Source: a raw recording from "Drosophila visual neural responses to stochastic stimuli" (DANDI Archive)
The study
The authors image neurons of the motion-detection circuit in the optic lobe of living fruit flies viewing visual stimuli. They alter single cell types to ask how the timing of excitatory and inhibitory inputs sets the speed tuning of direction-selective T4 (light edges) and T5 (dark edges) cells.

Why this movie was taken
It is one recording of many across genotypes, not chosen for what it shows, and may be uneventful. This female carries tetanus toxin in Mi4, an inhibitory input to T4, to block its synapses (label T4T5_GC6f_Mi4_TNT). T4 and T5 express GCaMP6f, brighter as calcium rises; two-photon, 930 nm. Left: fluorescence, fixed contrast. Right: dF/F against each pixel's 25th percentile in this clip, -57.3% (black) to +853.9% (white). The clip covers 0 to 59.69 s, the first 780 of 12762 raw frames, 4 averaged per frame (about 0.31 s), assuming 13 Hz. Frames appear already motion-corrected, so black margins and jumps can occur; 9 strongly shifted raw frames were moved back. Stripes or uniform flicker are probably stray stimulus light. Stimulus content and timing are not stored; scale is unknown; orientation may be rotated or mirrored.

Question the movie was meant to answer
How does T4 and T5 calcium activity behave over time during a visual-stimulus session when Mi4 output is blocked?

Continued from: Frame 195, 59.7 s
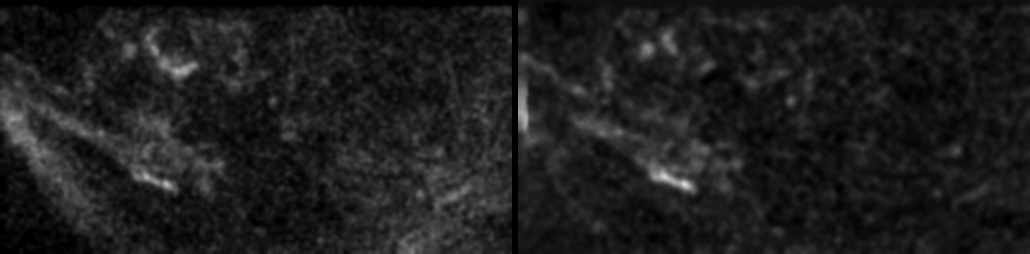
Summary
T4 and T5 cells turn visual motion into direction-selective calcium signals. From other work, Mi4 gives T4 delayed GABAergic inhibition (PMC8891015), which toxin should block here, while T5 lacks this major direct input.

The labelled population was mostly quiet between four orderly responses, each crossing the tissue in about 2-3 s. Activity ran from near to far at 10.8-13.5 s and, at about half the strength, at 23.1-25.5 s. It then ran from far to near at 33.2-36.3 s and more weakly at 45.8-48.3 s. A near-side group was rising at 59.7 s as the clip ended. Brief far-only flares at 17.5 and 40.9 s had no such order.

Stray light outside the tissue rises around the two strong responses, falls around the two weak ones and starts to rise again at the end. The display was therefore probably crossed by a light edge, then a dark edge, in one direction, and then by the same pair in reverse. On that reading the strong responses are mainly T4 and the weak ones mainly T5. Repeated depth shifts also altered which neurites were visible.

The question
This movie answers the question partly. With Mi4 output presumably blocked, T4/T5 calcium stays low for seconds at a time, then rises in localised groups that hand over every few hundred milliseconds in an order that reverses between stimuli. In the strong responses a typical site stays above half its peak for about 0.8-1.0 s, with no obvious tonic overactivity or lingering calcium. Two control-labelled flies, recorded the same way, respond in the same periods, with typical widths of about 0.8-1.2 s.

It cannot show what Mi4 block changed. That comparison is small and mixes different planes, GCaMP6f decay and the 0.31 s sampling limit timing, and there is no exact stimulus record or range of speeds. Stray light suggests which responses are T4, but the indicator does not prove it. Remaining inhibition could also preserve recovery, so speed tuning is untested.

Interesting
1. Responses running in opposite orders used largely separate, adjacent lanes of neurites, while responses running the same way shared a lane whether the screen brightened or darkened. This fits T4 and T5 axons of one preferred direction meeting in one lobula plate layer (PMC5582866), so some direction selectivity probably survives Mi4 block. Confidence is high in the order and moderate in the layers, because depth shifts contribute. Repeated edges in logged directions, with volumetric imaging, would test it.

2. The edge band responded strongly to both brightenings, whatever the direction, but barely or not at all to the darkenings. It could be T4 dendrites in the medulla, where all four direction types mix. Confidence is moderate. A T4-only driver or a structural marker would help.

3. Far processes flared alone at 17.5 and 40.9 s while the background stayed bright. This could be spontaneous or local input, or neurites drifting into focus. Confidence is low. Recording under constant light, with and without Mi4 block and with a calcium-insensitive red marker, would separate these.

